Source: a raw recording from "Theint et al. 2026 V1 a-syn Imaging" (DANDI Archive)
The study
Lewy body dementias involve alpha-synuclein aggregates in cortical neurons and impaired visual perception. The authors inject primary visual cortex (V1) of Thy1-jRGECO1a mice with alpha-synuclein pre-formed fibrils, which seed aggregates, or a control solution, and image the awake mice through a cranial window over the following months.

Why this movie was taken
It samples spontaneous activity in upper-layer V1, 3 months after injection, in an awake head-fixed mouse facing a black screen; no visual stimulus is given. The file does not say which injection this mouse received. jRGECO1a is a calcium indicator, brighter when neurons and their processes fire; it does not report aggregates. Left: fluorescence in grey. Right: same field, rise above each pixel's 30th percentile (0 to +68%); faint flickering grain is photon noise. Pixels 1.1 µm, each panel about 410 µm wide. The clip is a 60 s excerpt of a 300 s recording (10 Hz), four raw frames averaged, 0.4 s per frame, so brief events are blurred. Frames were rigidly aligned; motion in depth and bleaching are uncorrected. Orientation may be rotated or mirrored.

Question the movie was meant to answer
How much, where and when are V1 neurons spontaneously active in this field, for comparison across treatments and months?

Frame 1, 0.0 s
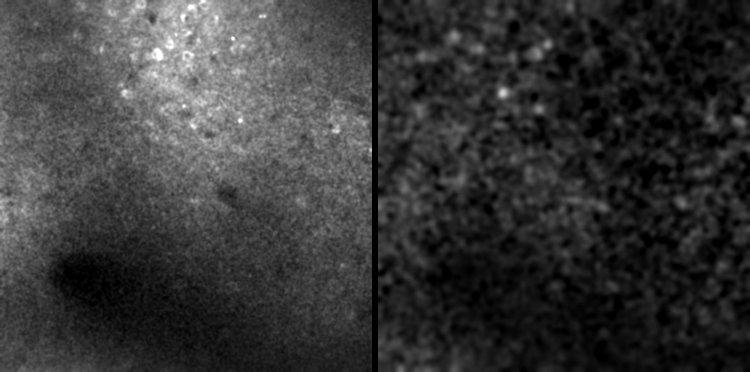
The field is upper-layer visual cortex, where Thy1-driven jRGECO1a labels mainly excitatory pyramidal neurons. Their cell bodies appear as small rings because the indicator fills the cytoplasm and largely spares the nucleus, and the haze between them is neuropil, the mesh of dendrites and axons. Resolvable somata cluster in one bright region; the large dark area is probably shadowed by an overlying vessel or poorly labelled, so silence there would mean little. Small, very bright puncta may be indicator trapped in lysosomes, which is known for jRGECO1a, also in the Thy1 lines (PMC6181368), rather than activity.

When a pyramidal cell spikes, voltage-gated channels admit calcium, jRGECO1a binds it and brightens, then dims within a few hundred milliseconds as pumps and buffers clear it. With no visual stimulus, firing reflects recurrent cortical drive, arousal and movement. The study asks whether seeded alpha-synuclein aggregates alter this activity; this animal's treatment is unknown, and aggregates are invisible here.

At this moment few somata are active. One soma at the edge of the cluster stands clearly above its baseline, probably having just fired, and a few others, including one of the brightest cells, are weakly raised. The diffuse signal is raised too, by roughly a tenth over most of the field. That could be shared activity in the neuropil or a slightly different focal depth, so sparse somatic firing does not show that the processes are quiet.

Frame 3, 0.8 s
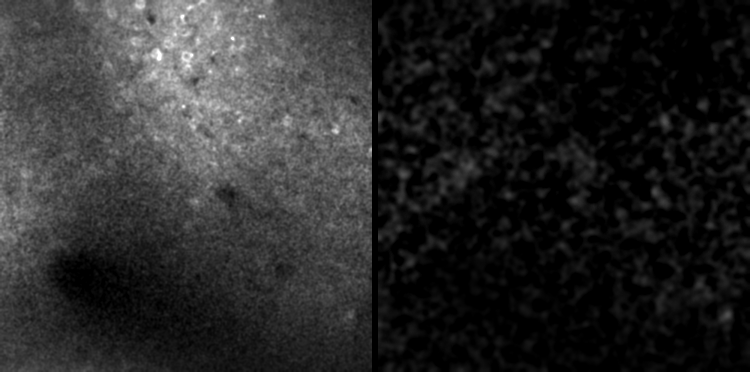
The sparse firing turns over quickly, and then the tissue probably shifts in depth. The soma at the edge of the cluster falls back toward baseline by 0.4 s, while the small bright puncta nearby hold steady. That fits a brief calcium transient being cleared and supports the earlier reading that this cell had just fired. At 0.4 s a different soma, well away on the cluster's far flank, brightens alone, so the two cells were not firing together.

By 0.8 s nearly the whole field has dropped, but this should not be read as network silencing. Some rings and a steady punctum fade, and new dark gaps, probably vessels or unlabelled cells, come into view, as expected if the brain moved and a slightly different layer is now in focus. The mouse may have moved, though its behaviour is not shown. The flank soma's disappearance is therefore ambiguous: calcium clearance or loss of focus. One weakly raised cell at the far margin could likewise be newly in focus rather than active.

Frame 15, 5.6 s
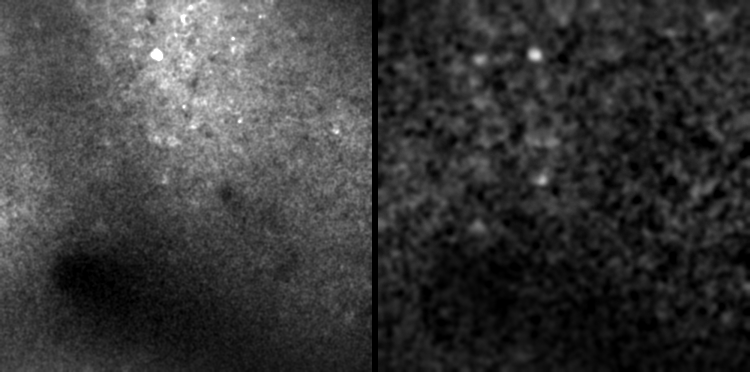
The population stays sparse, with individual pyramidal cells taking turns to fire, until one of the brightest cluster cells responds strongly. An isolated soma at the far flank is raised at 1.6 s and another at the cluster's edge at 3.2 s. At 2.8 s two somata about 30 µm apart below the cluster flare together with one on the distant margin. The pair is almost back at baseline one frame later, although the field as a whole brightens slightly, as expected when a short burst ends and calcium is cleared. Single cells in and beside the cluster flare as briefly at 4.0 and 4.4 s.

By 5.2 s one of the brightest cells, about 15 µm from the one active at 4.0 s, gives the strongest response so far and holds it at 5.6 s. Its ring fills into a disc, probably because a large calcium load makes the cytoplasm around the nucleus glow. A flank soma and one below the cluster are raised with it at 5.6 s, perhaps sharing recurrent input or an arousal change.

The weaker field-wide rise could be neuropil activity, but rings and dark gaps seen through 4.8 s soften at the same time, so the focal plane probably moved as well. That makes the weaker cells uncertain; two successive bright frames make the strongest cell's rise convincing.

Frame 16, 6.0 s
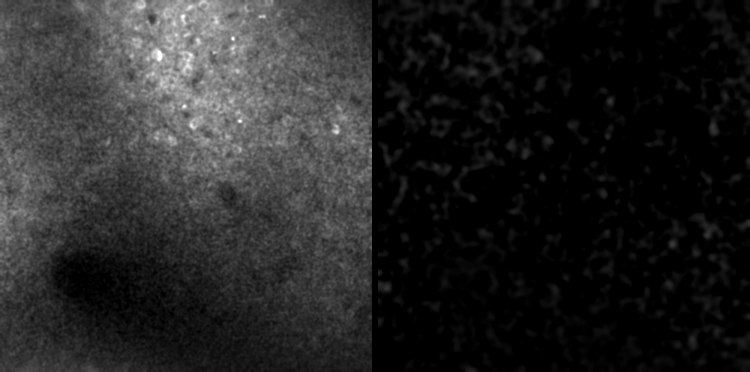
The strongest neuron's response ends within 0.4 s, which calcium clearance can explain, while the neuropil and the two weaker cells fall with it, probably helped by the brain settling back in depth. The bright cell drops from about 60% to about 14% above baseline and returns from a filled disc to a ring around its dim nucleus. In Thy1-jRGECO1a visual cortex the signal halves in about 110–180 ms once a response ends (PMC6181368), so one 0.4 s frame is long enough to lose most of a transient. Having been high in two successive frames, this was most likely a short spike burst that then stopped.

The field as a whole dims by roughly a tenth at the same moment, and dark gaps and resting rings sharpen again. A small shift in focus would do that; a fall of calcium in the neuropil could add to it. The weaker cells, which rose and fell only with the field, therefore remain uncertain.

No soma clearly fires now, but this moment is poor evidence for network quiet.

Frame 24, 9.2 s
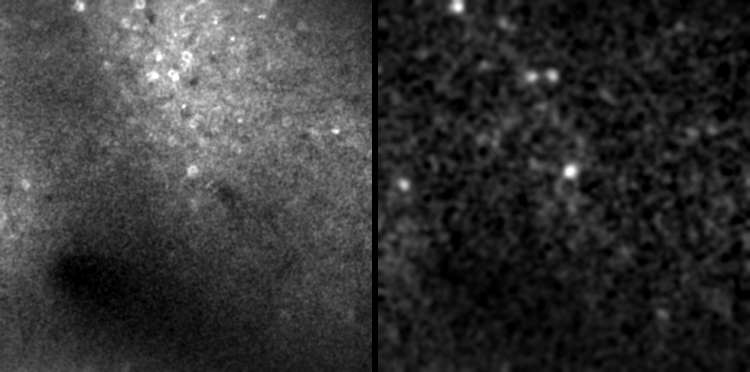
Pyramidal cells move from a lull into a loose burst, with scattered neurons joining over several hundred milliseconds. Up to 8.0 s activity is faint: a far-margin soma and one other are weakly raised at 6.8 s, and weak, diffuse rises at 6.4 and 7.2 s could be neuropil activity or small depth shifts. At 8.4 s a soma toward the opposite side begins to rise, and by 8.8 s it is bright together with one on the far flank and two weaker cells near the far margin. At 9.2 s the flank cell is still bright, the opposite cells have largely faded, and others have joined: a neighbouring pair about 20 µm apart inside the cluster, one beside the cluster at the very edge of the field, and one below the cluster that was only faint at 8.8 s.

This evidence is stronger than that for the weaker cells at 5.6 s, because rings stay sharp, the pair keep dim nuclei, and cells rise and fall at different times. Calcium from repeated spikes probably built up in the cell below the cluster. Staggered recruitment suggests recurrent input or arousal raising excitability, though neither is measured. A slight focus change at 9.2 s may contribute to the weak background rise and the fading at the margin.

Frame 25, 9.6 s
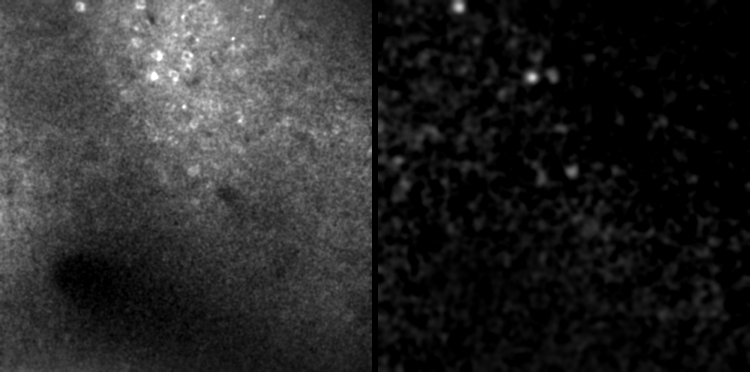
The loose burst is thinning out, with each neuron on its own time course, and a small depth shift probably adds to the fading. The bright spot on the far margin was itself active: it brightened at 8.8 s, was weaker at 9.2 s and is back at its local baseline now, a sequence that clearance of calcium after a burst explains. Across that side the neuropil also drops and small dark gaps sharpen, so refocusing may have hastened its disappearance.

Two somata stay raised against this falling background: the one at the field's edge beside the cluster and one member of the neighbouring pair. Their calcium is probably still elevated, from continued spikes or slow clearance; the pair member is even slightly stronger than at 9.2 s and now looks more like a filled disc. Its partner dims to little more than half, so their joint rise did not last equally.

The cell below the cluster falls to less than half and the flank cell nearly vanishes within the same frame. Calcium clearance is fast enough for both, but defocus could contribute, so these drops time the burst's end only loosely.

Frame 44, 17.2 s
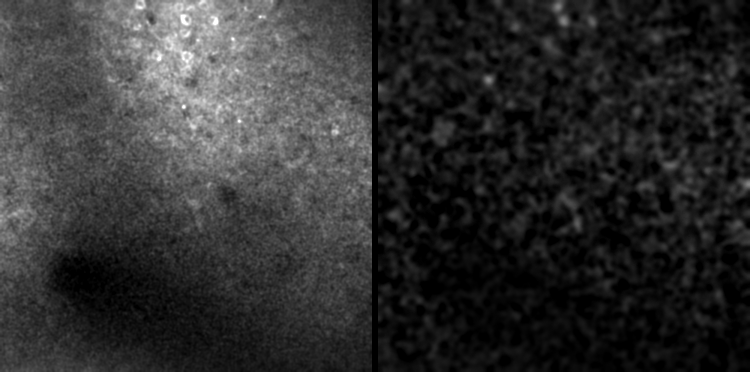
Pyramidal cells return to firing one or a few at a time after the loose burst, and the far margin contains a strongly active neuron. At 10.0 s two well-separated somata flare, one at the cluster's upper side and one, stronger, toward the far margin, and both are nearly back to baseline at 10.4 s. By 10.8 s almost no cell is raised, but the whole field has dropped, so depth clouds that lull. The same upper-cluster soma brightens again at 12.0 s and the cell at the field's edge at 13.6 s.

The margin neuron rises at 14.4 s and peaks at 14.8 s while two cells near the cluster's opposite flank are raised less strongly. It dims over the next second as a structure about 15 µm away becomes faintly raised, perhaps a neighbour or its own dendrite. Background brightness changes little over this time, so a spike burst and calcium clearance fit better than refocusing alone. By 17.2 s it resembles a small ring, as a soma should.

A different cluster soma stays raised from 15.2 to 16.4 s and largely falls by 17.2 s while its ring stays sharp, as clearance predicts. The faint diffuse rise remaining could be neuropil or depth.

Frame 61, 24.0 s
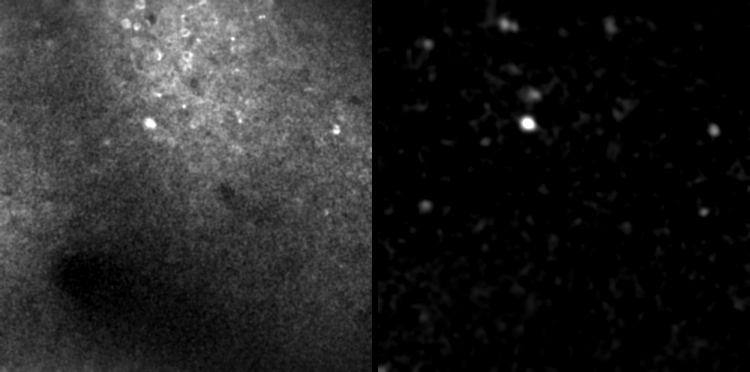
Pyramidal cells move from scattered single firing into a wider burst, and one neuron at the lower outer edge of the cluster gives the strongest response so far. Before that, the far-margin cell flares at 19.6 s, largely fades by 20.8 s and flares again at 21.6 s, as expected from repeated spike bursts with calcium clearance between. The structure 15 µm away brightens without it at 18.4 s, so it is more likely a separate neuron than that cell's dendrite. Other somata join at 21.2–22.0 s, including the cell below the cluster.

By 22.8 s the outer-edge soma, barely visible at rest, glows as a filled disc. It is not the cell at the field's edge that fired at 13.6 s. A cell about 30 µm away and several on both flanks, more than 100 µm from it, rise in the same frame, about ten in all. At 23.2 s another far-margin neuron flares as its neighbour fades. Shared recurrent input or arousal could recruit such dispersed cells.

At 24.0 s the whole field drops and dark gaps sharpen, probably another depth shift, so the weaker cells' fading is ambiguous. The outer-edge soma stays bright regardless, having been high for five frames, consistent with sustained spiking.

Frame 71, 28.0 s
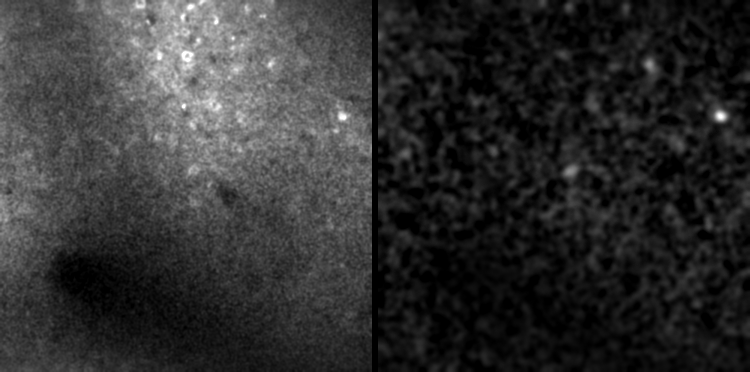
The wider burst breaks up, and pyramidal cells return to brief, staggered firing. The outer-edge soma drops from its very strong response to a faint remnant by 24.8 s and is lost by 25.2 s, so any sustained spiking has ended. Calcium clearance fits, though refocusing may have sped up the fall.

The two far-margin neighbours trade places: one is raised at 24.0 s, the other flares at 24.8 s, fades by 25.2 s and flares again at 28.0 s. This supports two separately firing neurons, although small tissue shifts could exaggerate the switch. A cluster soma stays raised from 24.8 to 25.2 s. The cell below the cluster brightens at 24.8 s, fades, and returns at 28.0 s with a soma on the margin side of the cluster, perhaps through shared recurrent drive.

The diffuse signal drops at 26.0 and 27.2 s and rises between and after. Such fast, field-wide swings probably reflect depth motion more than neuropil activity, making those lulls and the single soma seen at 26.8 s uncertain.

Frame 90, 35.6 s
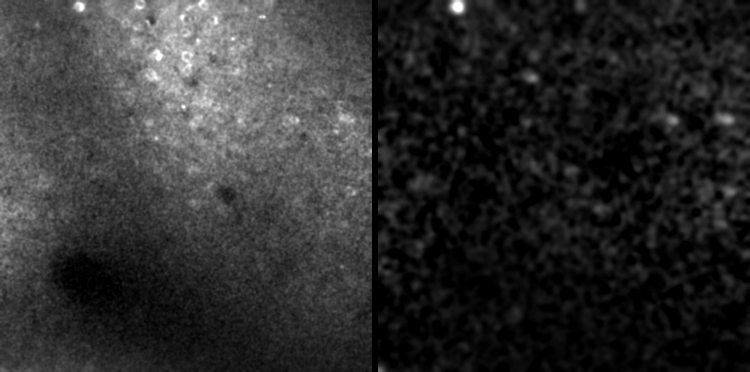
After a lull, the network returns to strong firing that passes from one set of pyramidal cells to another. Only scattered weak somata are raised at 29.2 s, and none clearly at 30.4 s; that lull lacks a field-wide drop, so it is better evidence of quiet than earlier ones. One of the paired margin neurons ends it at 31.2 s. A cell on the distant margin, faint at 29.2 s, brightens at 32.0 s and remains weakly raised at 33.2 s.

At 33.2 s one of the brightest rings fills into a disc while neighbouring rings stay sharp, then fades over three frames to a ring by 34.4 s. A large calcium load, gradually cleared, explains this better than refocusing.

The outer-edge soma of the 22.8 s burst dominates again at 34.0–34.4 s, with a weak extension that may be a dendrite or neighbour. The cell 30 µm from it and distant flank cells that rose with it at 22.8 s are raised again too, as if the same loosely coupled group had been re-engaged. Such recurring ensembles are known in mouse visual cortex (PMC8376248).

By 35.2 s that group has faded and the cell at the field's edge, last strong at 9.2–13.6 s, gives the largest response so far, with the same cluster soma that joined it at 9.2–9.6 s. These separate peaks argue against one synchronous drive.

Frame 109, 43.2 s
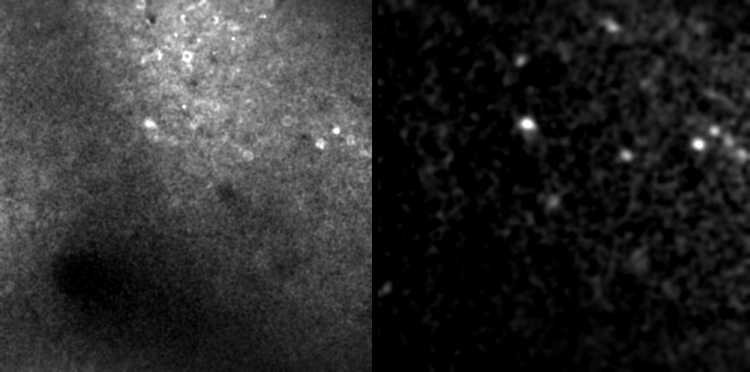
Pyramidal cells shift from brief, one-at-a-time firing to longer, overlapping activity, ending with several far-margin neighbours raised together. The strongly firing cell at the field's edge is dimmer by 36.8 s and gone by 38.0 s, as expected when spiking stops and calcium is cleared. The upper edge soma that stood out at 0.0 s is raised from 37.2 s and peaks at 38.0 s with a cluster soma, and is lost by 39.2 s.

The outer-edge neuron of the 22.8 and 34.4 s episodes then fires again at 40.0 s and stays raised, rising and falling, through 43.2 s. At 40.0–40.4 s its near neighbour and the distant flank cells that accompanied it before are raised for a third time, which supports a recurring group; common input or brain state could produce it. Its activity persists while the whole field repeatedly drops and recovers, so repeated spike bursts explain it better than refocusing.

At the margin, one neuron is a raised ring at 42.0 s against a low background and a bright disc by 43.2 s, suggesting accumulating calcium. Neighbours within about 50 µm join it, including one of the two cells that earlier alternated, while the other of that pair stays at baseline. Shared local recurrent input could recruit them, but rings there also sharpen, so a new focal plane may exaggerate the weaker cells.

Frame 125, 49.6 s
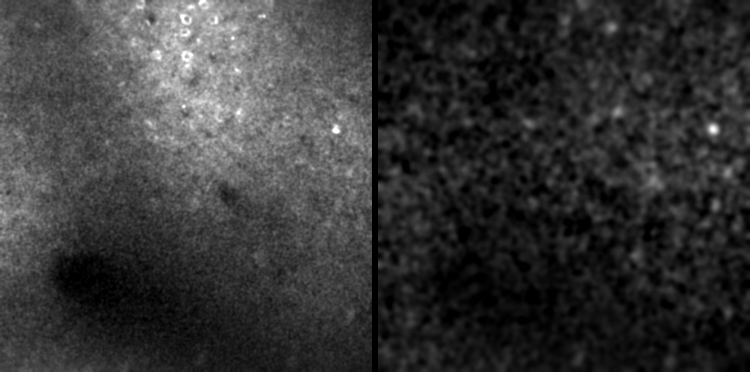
The overlapping activity breaks up by about 46 s, and after a sparse stretch a far-margin neuron fires almost alone. At 43.6 s the whole field dims sharply for one frame and every raised cell dips. The strongest margin neuron returns to its former level at 44.0 s, so this dip is more likely depth movement than a pause in firing. It stays raised through 45.2 s, the outer-edge neuron fades over the same time, and a cell about 45 µm from the margin neuron toward the cluster appears only at 44.4 s. At that moment several margin cells show dim nuclei, so they were in focus, and their different time courses support real, staggered firing.

At 45.6 s the cell below the cluster flares, one of the largest brief responses so far, and is nearly back to baseline in two frames, as expected when a short burst ends and calcium is cleared. From 46.4 to 48.8 s the field is mostly low and margin somata become hard to find, so silence there is unproven. Yet one cluster soma fires clearly at 46.8–47.2 s, and another, raised at 44.8–46.0 s, is weakly raised again at 47.6 and 48.4 s, so the cluster was not silent.

At 49.6 s the margin cell that fired at 14.8 and 19.6 s flares without its recently stronger neighbour, so shared drive does not always recruit both. The diffuse rise with it could be neuropil or refocusing.

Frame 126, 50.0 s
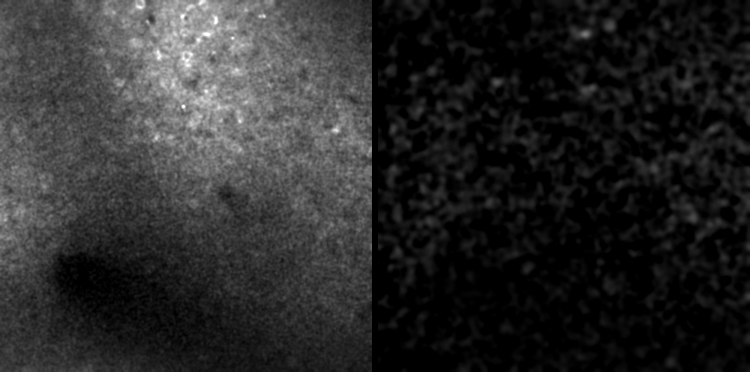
The far-margin neuron's flare ends within one frame while the brain probably also moves, so calcium clearance and loss of focus cannot be separated here. Its signal collapses within 0.4 s to a faint, stretched remnant, while the whole field's rise drops. That speed alone does not rule out clearance: in Thy1-jRGECO1a visual cortex the signal halves in about 110–180 ms after a response (PMC6181368). What points to movement is the resting tissue. Cluster somata that were clean rings at 49.6 s now appear as fragments, although their neighbours stay in place, and a calcium change would not break up a ring. A small shift in depth explains this better than sideways drift.

One soma-sized spot beyond the cluster stays weakly raised in both frames, so that neuron may still hold elevated calcium. A new spot nearby, toward the cluster, coincides with a streaked bright structure and could be part of a soma brought into focus rather than a cell that has just fired. The diffuse rise at 49.6 s falls just as abruptly; refocusing probably contributes, but a fall of neuropil calcium is also fast enough.

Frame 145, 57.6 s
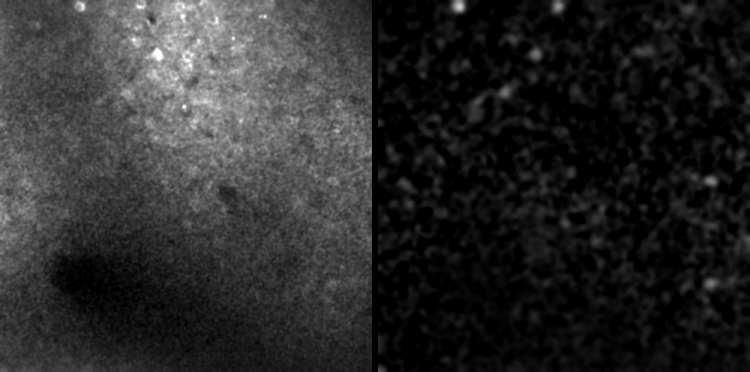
Pyramidal cells go from a lull back to staggered firing, with different neurons taking over roughly every second. After the movement, one soma at the upper end of the cluster is weakly raised at 51.2 s. By 52.4 s the signal drops across the cluster and far margin, probably with depth, so silence there means little. At 53.6 s the background partly recovers but no cell clearly fires, which is better evidence of real quiet.

At 55.2 s the bright ring that filled at 33.2 s brightens again, more weakly, with a far-margin soma. It is a plain ring again by 56.0 s, consistent with a calcium load that has been cleared. One of the paired margin neurons fires strongly at 55.6 s and fades within a frame.

The cell at the field's edge then fires strongly by 56.0 s, together with the cluster soma that accompanied it at 9.2 and 35.2 s, so these two may share input. It is still raised at 57.6 s, its dim nucleus visible, suggesting repeated spikes or slow clearance. One of the brightest cluster cells, the one that responded at 5.2–5.6 s, flares into a disc at 57.2 s and is weaker at 57.6 s, while other flank and margin cells rise more faintly. This handover suggests loosely shared recurrent drive rather than one synchronous event.

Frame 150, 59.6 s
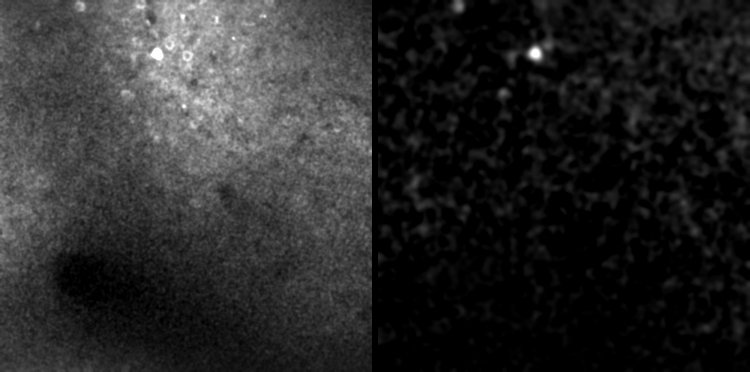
Firing keeps passing between pyramidal cells, and the clip ends with one of the brightest cluster neurons giving a strong response. The flank cell at the field's edge stays raised through 59.2 s and weakens by 59.6 s, so its activity outlasts a single brief transient and probably reflects repeated spikes. A neuron toward the far margin appears as a ring at 58.4 s and brightens at 58.8 s, but is lost by 59.2 s as that side's background drops. Rapid calcium clearance and refocusing could both contribute.

Within the cluster, two somata about 15 µm apart take turns: one is raised at 58.8 s, the other peaks at 59.2 s, and neither is clearly raised at 59.6 s, when a bright neighbour flares into a disc. That neighbour had already responded at 57.2 and 58.0 s, dipped at 58.4 s and climbed again through 59.2 s, and nearby rings stay sharp, supporting repeated bursts with accumulating calcium. Yet another ring newly appears beside it, so a depth shift may exaggerate the handover. Overall, this minute shows sparse, staggered activity with occasional loose bursts; it cannot reveal whether alpha-synuclein altered it.

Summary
Thy1-driven jRGECO1a fills the cytoplasm of mainly excitatory pyramidal neurons, so resting somata look like rings. Spiking admits calcium, which brightens them until pumps and buffers clear it; in these lines the signal halves in about 110–180 ms (PMC6181368), so a brief response can end within one 0.4 s frame. Without a visual stimulus, firing reflects recurrent drive and brain state, neither of which was measured.

Activity was mostly sparse and staggered. One soma stood out at 0.0 s, and scattered cells formed a loose burst at 8.8–9.2 s. A wider burst followed at 22.8–24.0 s, with about ten somata raised at its start and one outer-edge neuron strongest. It broke up by about 25 s. After a fairly convincing lull at 30.4 s, strong firing passed between cells (33.2–35.6 s). The outer-edge neuron fired again at 34.0–34.4 s and for several seconds from 40.0 s, overlapping with far-margin neighbours at 42.0–45.2 s. One margin cell fired almost alone at 49.6 s, and a bright cluster neuron flared at 59.6 s. Fast field-wide swings, largest around 6.0, 43.6 and 49.6–50.4 s, came with small changes in which structures were sharp, so brain movement in depth probably contributes; neuropil activity may too.

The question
The movie answers this partly. Usually none to a few somata were clearly raised at once, and up to about ten during bursts. Active cells lay in the bright cluster, on its flanks and at the far margin. The frames at 0.0, 49.6 and 59.6 s show sparse firing; those at 9.2, 22.8 and 44.4 s show wider recruitment. At 24.0 s several cells stayed raised while the field dropped, which makes them convincing.

True rates and exact onsets are not resolved: averaging blurs brief events, depth movement can hide or mimic weak ones, and the shadowed region is uninformative. One minute from one animal of unknown treatment shows nothing about alpha-synuclein's effect.

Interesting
1. The outer-edge neuron was barely visible at rest yet gave one of the two largest responses (22.8–24.0 s), while several bright rings changed less. Low resting calcium, low expression or position slightly out of focus could explain this. The response is fairly certain, the cause is not. Volumetric imaging with a calcium-insensitive reference dye and cell-attached recording would help.

2. The same scattered cells kept firing together. The outer-edge neuron, a cell 30 µm from it and flank cells more than 100 µm away rose together near 22.8, 34.4 and 40.4 s. A cell at the field's edge and a cluster soma did so near 9.2, 35.2 and 56.0 s. Two margin neurons only 15 µm apart mostly fired separately. Recurring ensembles are known in this cortex (PMC8376248); with three main episodes each, confidence is moderate. Correlating full 300 s traces against shuffled data would test this.

3. Probable brain movement accompanied or followed several multi-cell episodes (9.2–9.6, 24.0, 43.6 s), but it also occurred without them. Arousal or locomotion might drive both, or movement may exaggerate recruitment. Confidence is low. Simultaneous pupil, running and axial-motion tracking would separate these.

